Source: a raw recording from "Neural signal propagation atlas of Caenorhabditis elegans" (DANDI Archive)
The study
The authors stimulate single head neurons one at a time with a cell-sized two-photon spot, usually about every 30 s, while imaging calcium across the head, to map how activity passes between neurons and compare this with the anatomical wiring. Neurons were named afterwards by NeuroPAL colours.

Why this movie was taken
It is an unselected excerpt from one of 113 wild-type-background recordings, and may be uneventful. An immobilized, awake young adult (AML462) expresses nuclear GCaMP6s (brighter = more calcium) and the light-activated actuator GUR-3/PRDX-2 throughout its neurons. Left: fluorescence; small spots are neuronal nuclei, much larger blobs probably not neurons. Right: dF/F against the first 7 s, orange up, blue down, saturating at ±83%, each frame averaged with the previous one. The aim at SMDVL is ringed from 3 s before each pulse, red during it; pulses at 7.6–8.1 s and 57.9–58.4 s. The clip covers 0–58.99 s at 2 volumes/s, so almost nothing follows the second pulse. Each frame is a maximum projection of about 25 planes, so depth is lost and nuclei overlap. No motion or bleaching correction: movement gives paired orange and blue edges. A flash only during a pulse may be laser artefact. Scale not recorded; the view may be rotated or mirrored.

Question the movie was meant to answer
Does calcium change in the targeted neuron or in other head neurons after stimulation, and if so where, when and in which direction?

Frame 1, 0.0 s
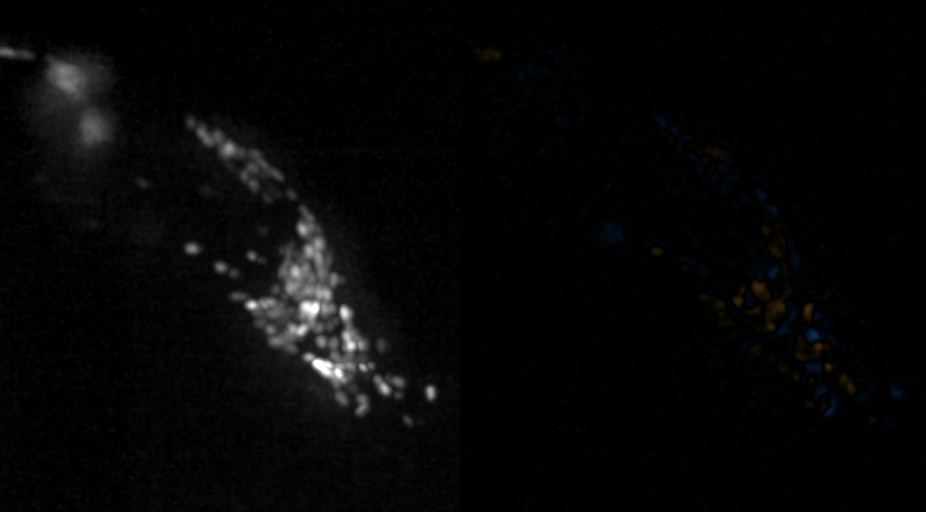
This is the head nervous system of an immobilized, awake worm. Its neuronal nuclei crowd into the ganglia around the nerve ring, where their processes make chemical synapses and gap junctions. The packed central mass is probably the lateral and ventral ganglia. The narrow file tapering away from it may be the retrovesicular ganglion leading into the ventral cord, and the large diffuse bodies beyond are probably gut or other non-neuronal tissue.

Most *C. elegans* neurons signal with graded potentials. Depolarization opens voltage-gated calcium channels, and nuclear GCaMP6s reports the resulting rise with some delay. Light acting on GUR-3/PRDX-2 should depolarize the target, SMDVL, a cholinergic motor neuron known from other work to drive head bending. The test is whether its calcium rises and whether partners follow, through synapses, gap junctions or extrasynaptic signals.

The network is now at its unstimulated baseline, 7.6 s before the pulse. Nuclei differ widely in brightness, which mixes resting calcium with reporter level and overlap in the projection. Weak rises and falls lie interspersed through the central ganglia, with no coordinated change. Some probably reflect spontaneous activity, but the adjacent opposite-signed pairs suggest slight tissue movement relative to the 7-s average.

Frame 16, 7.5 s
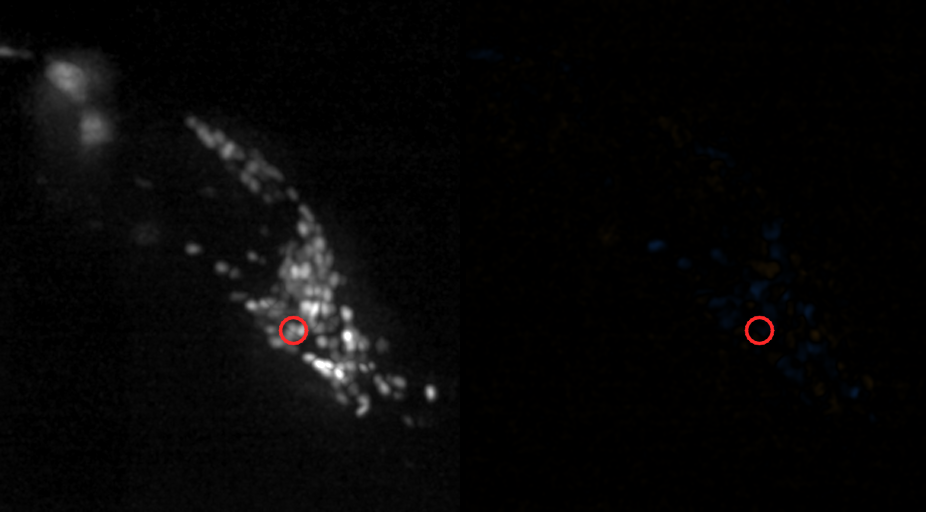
The network has stayed close to its resting baseline up to the pulse, and SMDVL shows no calcium response yet. The pulse is only just arriving, and the targeted nucleus stays close to its own baseline; the very faint rise there at 5–6 s was no larger than the flicker in its neighbours and has gone. That is expected this early: in other work, GUR-3 with PRDX-2 serves light and hydrogen peroxide sensing in pharyngeal neurons [PMC9521893], and that signal must still depolarize the cell, admit calcium and reach the nuclear GCaMP6s.

The clearest activity is not neuronal. A large diffuse body away from the ganglia brightens from about 2.5 s to roughly three times its resting signal by 6 s, then begins to fade. Neighbouring nuclei stay unchanged, so this is probably a calcium transient in a non-neuronal cell, and it began before the pulse. Among the neurons, one beyond SMDVL dims slowly by about a fifth, also before the light, while most show no sustained change. At 2 s the isolated nuclei jump and the central tissue shifts with them, recovering within a second, probably through a residual muscle or pharyngeal twitch rather than neurons firing together.

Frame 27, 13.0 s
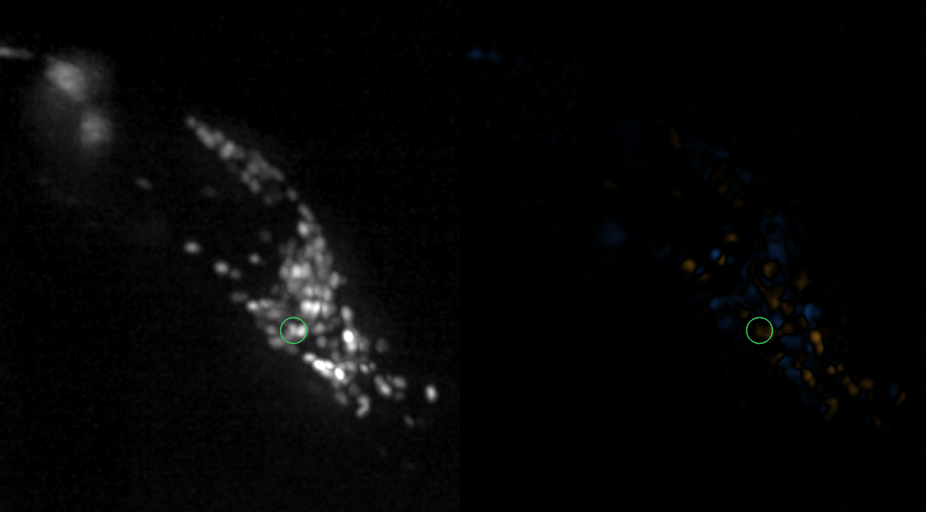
SMDVL shows no convincing calcium response in the five seconds after its pulse. The targeted nucleus stays near baseline, dips faintly at times, and gains only a faint rise at 13 s, when displacement edges surround it. GUR-3/PRDX-2 may have depolarized SMDVL too little to raise nuclear calcium detectably, or the light may have missed it; brighter nuclei overlap it in the projection and could also hide a small rise.

No clear downstream response emerges either. A small group of nuclei in the central ganglia stays modestly raised from 8.5 to 12 s, one outer member by about a fifth, but a weak rise there was already present by 7.5 s, so ongoing activity or displacement explains it as well as signalling from SMDVL. By 12–13 s, paired rises and falls edge many nuclei, including isolated ones, so the head tissue is probably shifting again. The diffuse non-neuronal body finishes decaying from its earlier transient and is back at rest by about 12 s. It looks lowered only because the reference period included that transient.

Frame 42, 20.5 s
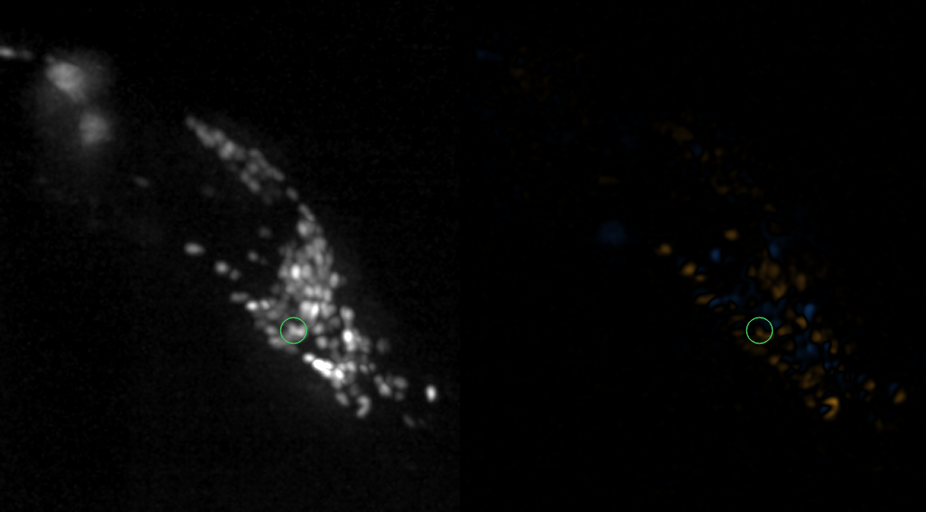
SMDVL still shows no sustained calcium rise, now up to about 12 s after its pulse. Its nucleus brightens faintly at 15.5 and 17 s, returns almost to baseline at 14 and 18 s, and brightens most at 19 s, just as displacement edges strengthen across the ganglia. It fades again by 20.5 s. Distant isolated nuclei share the same half-second flicker, so small tissue movements, probably from residual muscle or pharyngeal contraction, explain it better than a delayed response to GUR-3/PRDX-2.

A few other nuclei are steadier. One beyond SMDVL stays about a quarter below baseline, continuing a fall that began before the pulse, and another among the sparser nuclei also stays low, while some neighbours stay raised. These could be slow spontaneous calcium changes, but a lasting shift in tissue position or depth would look similar. Without an SMDVL response or a clear onset after the pulse, they cannot be attributed to synaptic signalling from it. The diffuse, probably non-neuronal body stays quiet after its earlier transient.

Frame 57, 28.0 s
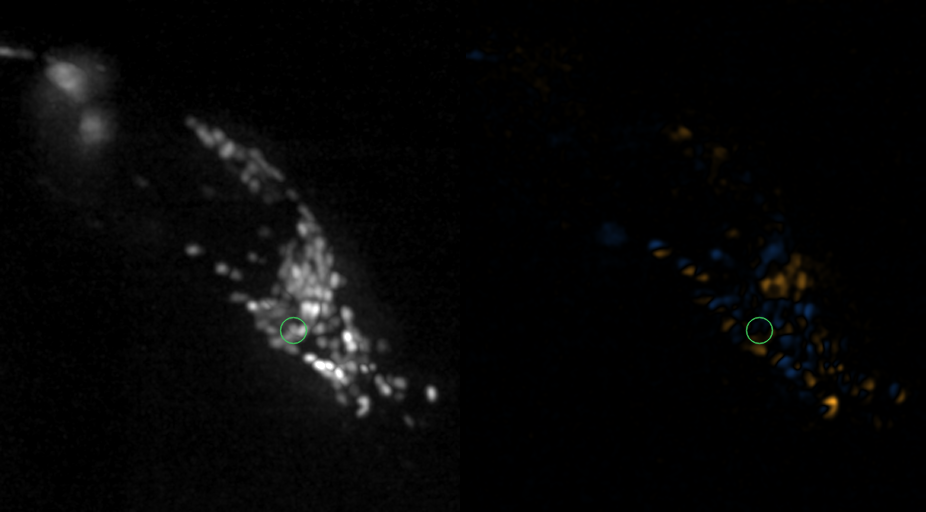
A small group of neurons in the central ganglia is probably becoming more active, while SMDVL remains unresponsive. From 25.5 s several neighbouring nuclei brighten together, clearly by 27–28 s, growing out of a weaker rise already there at 20.5 s. Over the same seconds a bright neuron beside them, raised since about 6 s, falls below baseline. The rise is broad and mostly of one sign, which favours calcium entry over pure displacement, though a shift in depth could contribute. If real, shared synaptic input or gap junctions might link the rising cells; immobilized worms are known from other work to show spontaneous, coordinated activity. The change comes 17–20 s after the pulse, too late to credit to SMDVL without a response there.

SMDVL's faint rise fades and its nucleus sits near or slightly below baseline from about 26 s, supporting movement as its cause. Isolated nuclei again carry matching opposite edges, so the tissue is displaced. One nucleus near the far end of the ganglia stays raised, but its dark crescent edge also suggests displacement.

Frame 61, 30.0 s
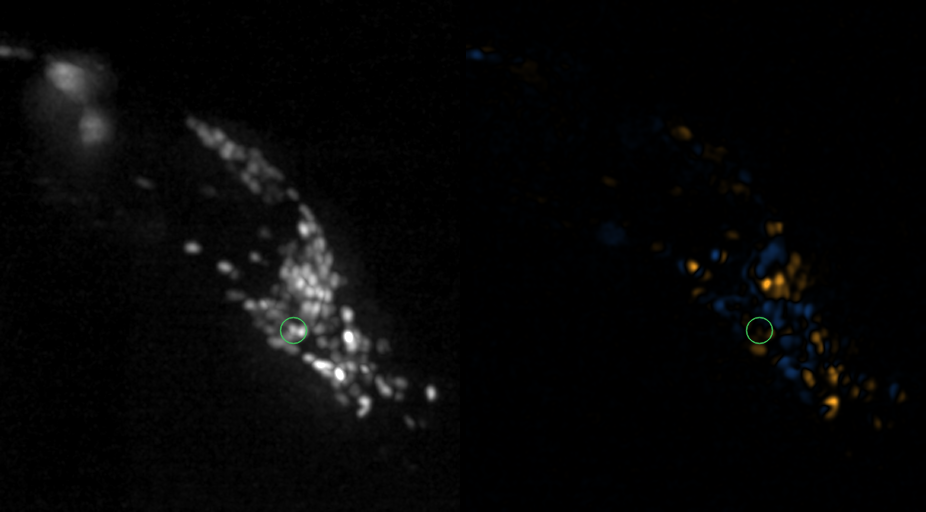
The small group of central neurons keeps its raised calcium, and the rise becomes concentrated in two adjacent nuclei, which brighten steadily from 29 to 30 s while the group's outer part dims slightly. The tissue shifts again at 29.5–30 s: one isolated nucleus loses its paired edges and its neighbour's pattern changes to a strong one-sided rise. The central rise outlasts that change, which strengthens the case for real calcium entry, probably sustained depolarization opening voltage-gated channels. The neighbouring patch below baseline persists too, so it may be a group of less active neurons, although a lasting depth change could still produce both.

Other rises appearing abruptly at 30 s, including a pair of nuclei at the edge of the central mass toward the tapering file, coincide with the shift and are probably displacement. SMDVL stays near baseline 22 s after its pulse, so nothing links the central activity to its stimulation.

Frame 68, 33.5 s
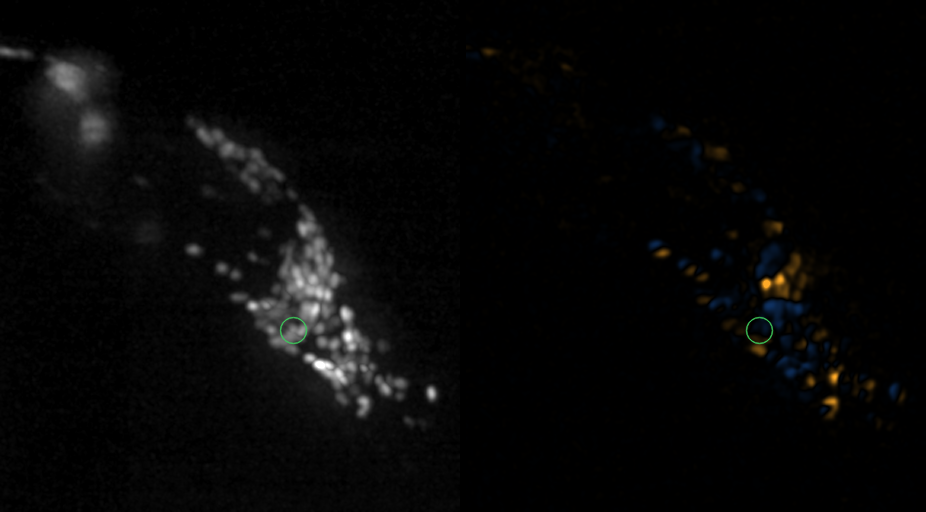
The small group of central neurons holds its raised calcium. Of the two adjacent nuclei, one reaches an early peak near 31 s while the other is still strengthening at 33 s, at roughly twice its baseline. Meanwhile the tissue shifts again: an isolated nucleus loses its strong one-sided rise after 30.5 s and, by 32 s, it and its neighbours carry matching opposite edges. That reversal marks its rise as displacement, whereas the central rise survives movement both ways, so it probably reflects sustained depolarization. The pair near the tapering file also stays modestly raised, which weakens my earlier reading of displacement there.

Patches on both sides of the active group remain below baseline, including one between it and SMDVL. Reduced activity, perhaps from inhibition, could explain them, but so could a lasting shift in position or depth. Beyond SMDVL, the neuron that had been low since about 10 s climbs back to baseline. The diffuse, probably non-neuronal body brightens abruptly from 33 s, starting what looks like a second calcium transient about 30 s after its first. SMDVL remains near or slightly below baseline, with no delayed response.

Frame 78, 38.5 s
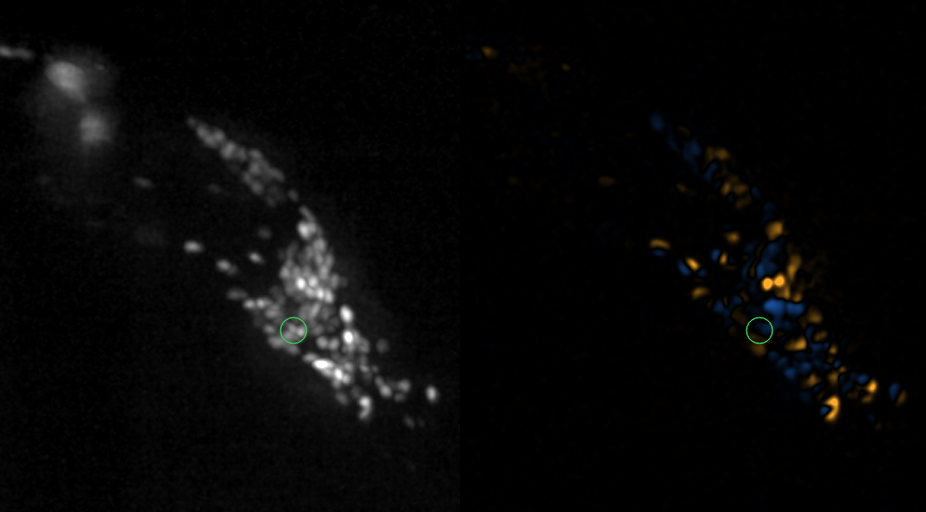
The two adjacent central neurons hold their raised calcium, now for about ten seconds, and most neighbours raised with them hold theirs too. One of the pair dips briefly at 37 s, but both are strong and compact at 38.5 s, when the isolated nuclei reverse their paired edges as the tissue shifts. Surviving that reversal again favours real, sustained calcium entry. Only the outermost member of the group has faded, so its depolarization may have ended sooner, though a depth change could also dim it.

The patches below baseline on both sides persist, and the one toward SMDVL deepens. Opposing activity is possible, but inhibition is not shown. A nucleus beyond SMDVL, away from the active pair, creeps up from about 33.5 s and brightens strongly from 37 s. SMDVL itself stays near or slightly below baseline, so the activity still looks spontaneous 30 s after its pulse. The diffuse non-neuronal body reaches about three times its resting signal by 34 s, holds until about 36 s and is fading at 38.5 s. Its second transient resembles the first in place, size and duration, so a recurring calcium event explains it better than a chance shift in depth.

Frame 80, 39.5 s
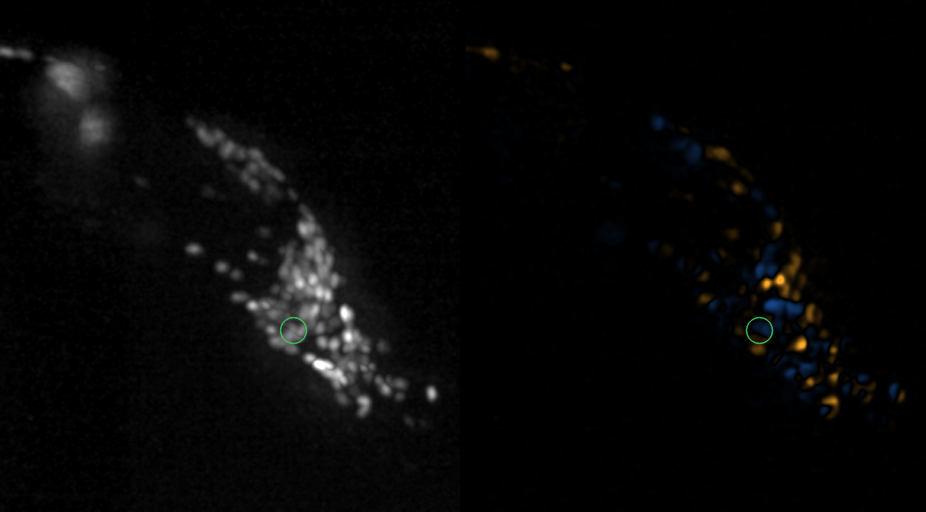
The two active central neurons keep their raised calcium as the tissue settles back toward its baseline position, which further supports sustained depolarization. By 39.5 s the isolated nuclei have lost most of their paired edges, and the crescent-edged nucleus near the far end has weakened, as displacement would predict. Both members of the active pair dim slightly, so their calcium may be starting to fall, though half-second changes here are no larger than their usual flicker.

The patches below baseline on both sides also outlast the settling. That favours lower calcium in those neurons over sideways movement, but a depth change remains possible and inhibition is not shown. The compact nucleus beyond SMDVL stays raised, and the neuron near it that was low until 30 s now rises clearly above baseline, so activity in this region is more likely to be real. SMDVL remains slightly below baseline on the side facing the central patch, with no delayed response 31 s after its pulse. The diffuse non-neuronal body is almost back at rest.

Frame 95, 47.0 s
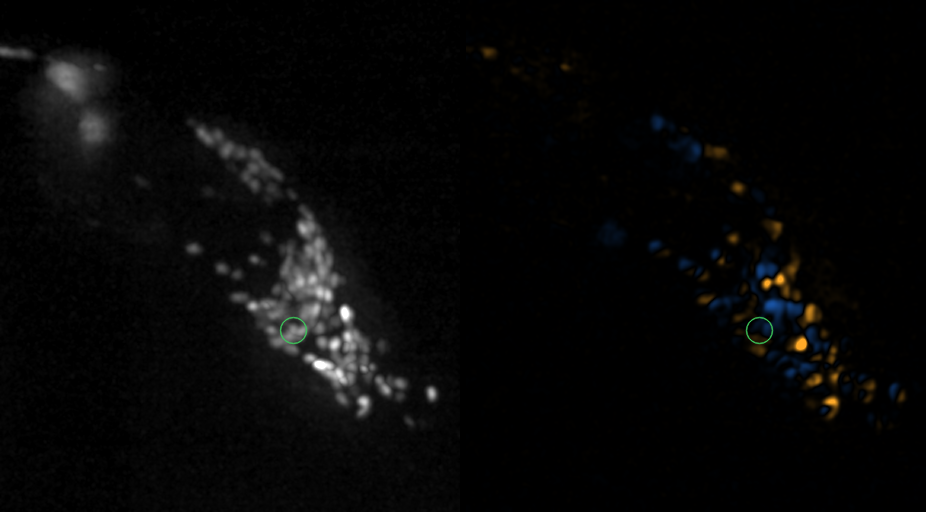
The two adjacent central neurons keep their raised calcium, now for about 18 s, while neurons beyond SMDVL continue to change. The pair is still strong at 47 s, and the slight dimming I took at 39.5 s as a possible start of decline did not continue, as both are bright again by 42 s. If the rise is real, voltage-gated calcium entry is probably balancing removal, giving a plateau rather than a brief transient.

The compact nucleus beyond SMDVL climbs further, past twice its starting brightness, and the formerly low neuron near it reaches a steady raised level by about 42 s. A very bright neuron between and beside them starts to dim, by about a fifth at 45 s. The patches below baseline also persist. Isolated nuclei regain matching opposite edges by 41 s and keep them, so the tissue has settled in a shifted position and a lasting depth change could still contribute, though it would have to change slowly and in opposite directions in adjacent cells.

The diffuse, probably non-neuronal body finishes its second transient by about 41 s and stays at rest. SMDVL remains at or slightly below baseline 39 s after its pulse, so nothing ties this activity to its stimulation.

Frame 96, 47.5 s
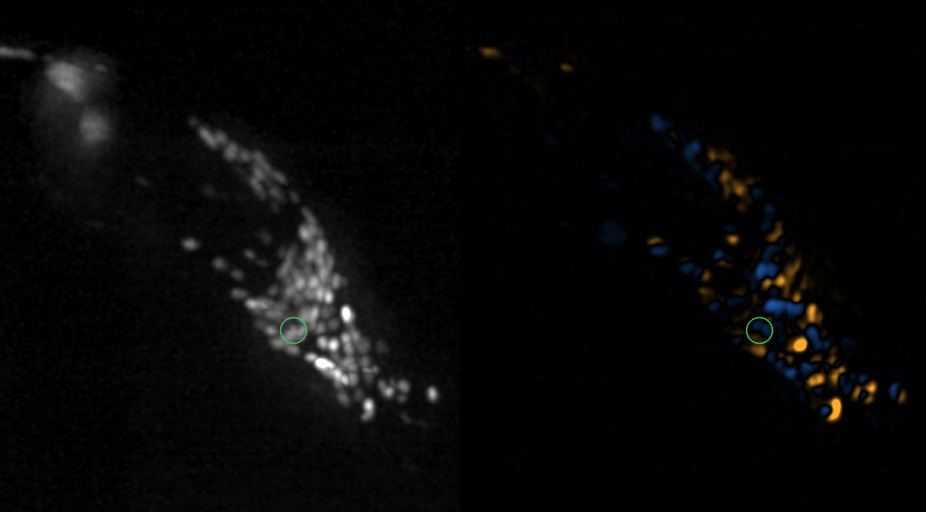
The head tissue shifts abruptly, probably through a small residual body-wall or pharyngeal muscle contraction, and the neurons show no clear new calcium response. The most isolated nucleus reverses its paired edges as it moves away from the main ganglia, while a nucleus at the opposite end moves outward and its crescent of apparent rise strengthens. The two regions move apart, so the tissue is deforming rather than sliding as a block. New mixed rises and falls along the tapering file fit the same deformation.

The two active central neurons dim together during this shift, although they remain above baseline. Their calcium may be starting to fall, but half a second of dimming during movement could equally come from displacement or depth change, so their plateau now looks less independent of movement. The nucleus beyond SMDVL stays strongly raised and the neighbouring patches stay below baseline. SMDVL shows no rise, almost 40 s after its pulse.

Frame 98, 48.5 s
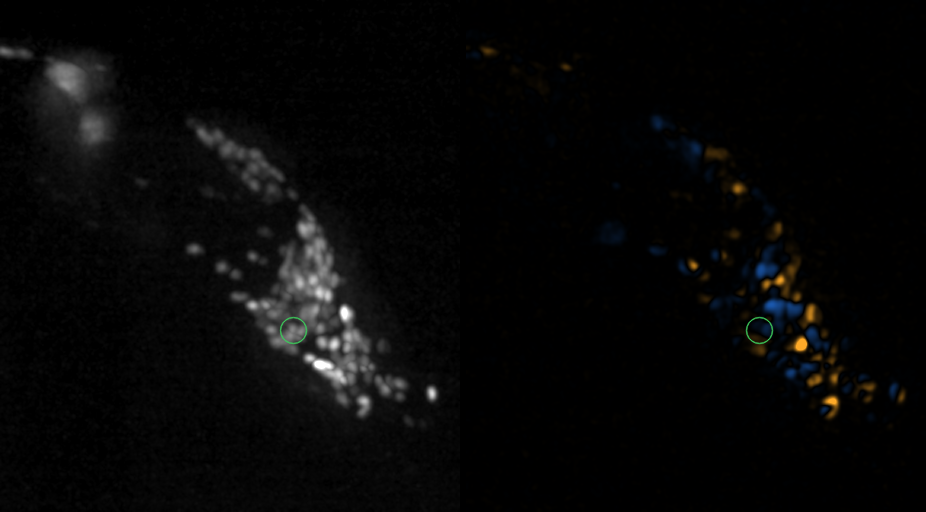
The head tissue relaxes from its brief contraction, and most of the mixed signal that came with it fades. Much of the deformation is already gone by 48 s: the tapering file and the nucleus at the opposite end have nearly recovered, while the most isolated nucleus is only part of the way back and returns toward the main ganglia by 48.5 s. A displacement this large that reverses within about a second fits a muscle twitch, in the body wall or pharynx. The patchy rises along the file shrink as it settles, which supports displacement rather than a burst of neuronal firing.

The two active central neurons stay modestly above baseline through the relaxation, without clearly regaining their earlier brightness. Their calcium may therefore be declining, though the tissue need not have returned to the same depth. The strongly raised nucleus beyond SMDVL and the neighbouring patches below baseline also persist, so they do not depend on this twitch. The bright neuron beside that raised nucleus is now about a third dimmer, continuing a fall that began before the twitch. SMDVL remains slightly below baseline on the side facing the low patches, with no rise 40 s after its pulse.

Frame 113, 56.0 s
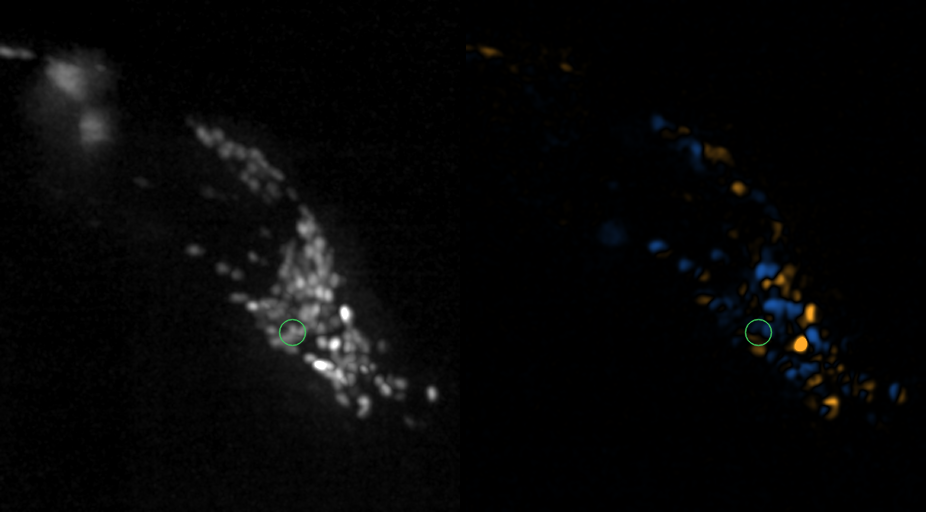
Several neurons keep drifting to new calcium levels as the network approaches the second pulse, still about 2 s away. The two active central neurons fluctuate from frame to frame, dimming at 52 and 56 s and recovering at 50 and 55 s, but beneath that flicker their average rise is about a quarter to a third smaller than at 40–47 s. That supports falling calcium, although small movements clearly add to the flicker: at 56 s the isolated nuclei also lose much of their paired edging.

The compact nucleus beyond SMDVL instead keeps climbing, to about three times its starting brightness, while the bright neuron beside it loses more than half its signal. The neuron on the other side of that bright cell stays raised. Neighbours moving steadily in opposite directions are hard to explain by one sideways shift and suggest real, opposed calcium changes, although a rotation in depth is still possible. The patches below baseline deepen slightly. SMDVL stays slightly below baseline on the side facing them, with no delayed response 48 s after the first pulse.

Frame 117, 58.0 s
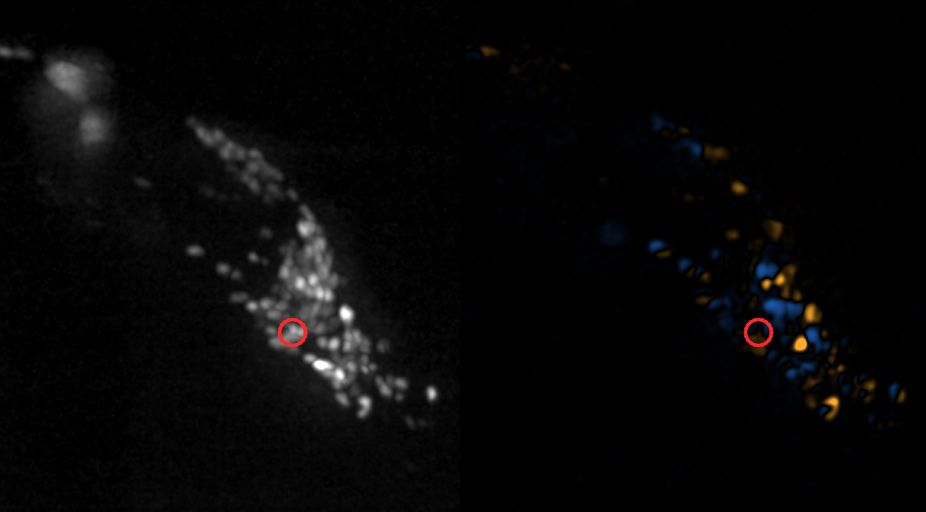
The network enters the second pulse in the same state, and SMDVL shows no clear calcium response yet. The light has been on for only about a tenth of a second, too short for GUR-3/PRDX-2 signalling and calcium entry to register strongly in nuclear GCaMP6s. SMDVL's nucleus sits near baseline: its slight dip toward the central patch is weaker at 58 s, and a faint rise lies along the opposite edge. That rise was already there by 57 s, before the pulse, and brightens by only about a tenth at 58 s, so overlap from a neighbour, the laser itself or the first trace of a response could each explain it.

The two active central neurons recover from their dip by 56.5–57 s, dim at 57.5 s and brighten again at 58 s. This repeats their pre-pulse flicker, so the last brightening cannot be credited to stimulation. The compact nucleus beyond SMDVL stays strongly raised and the neighbouring patches stay low, so the second stimulus meets an already altered baseline, whether from lasting activity or a change in depth.

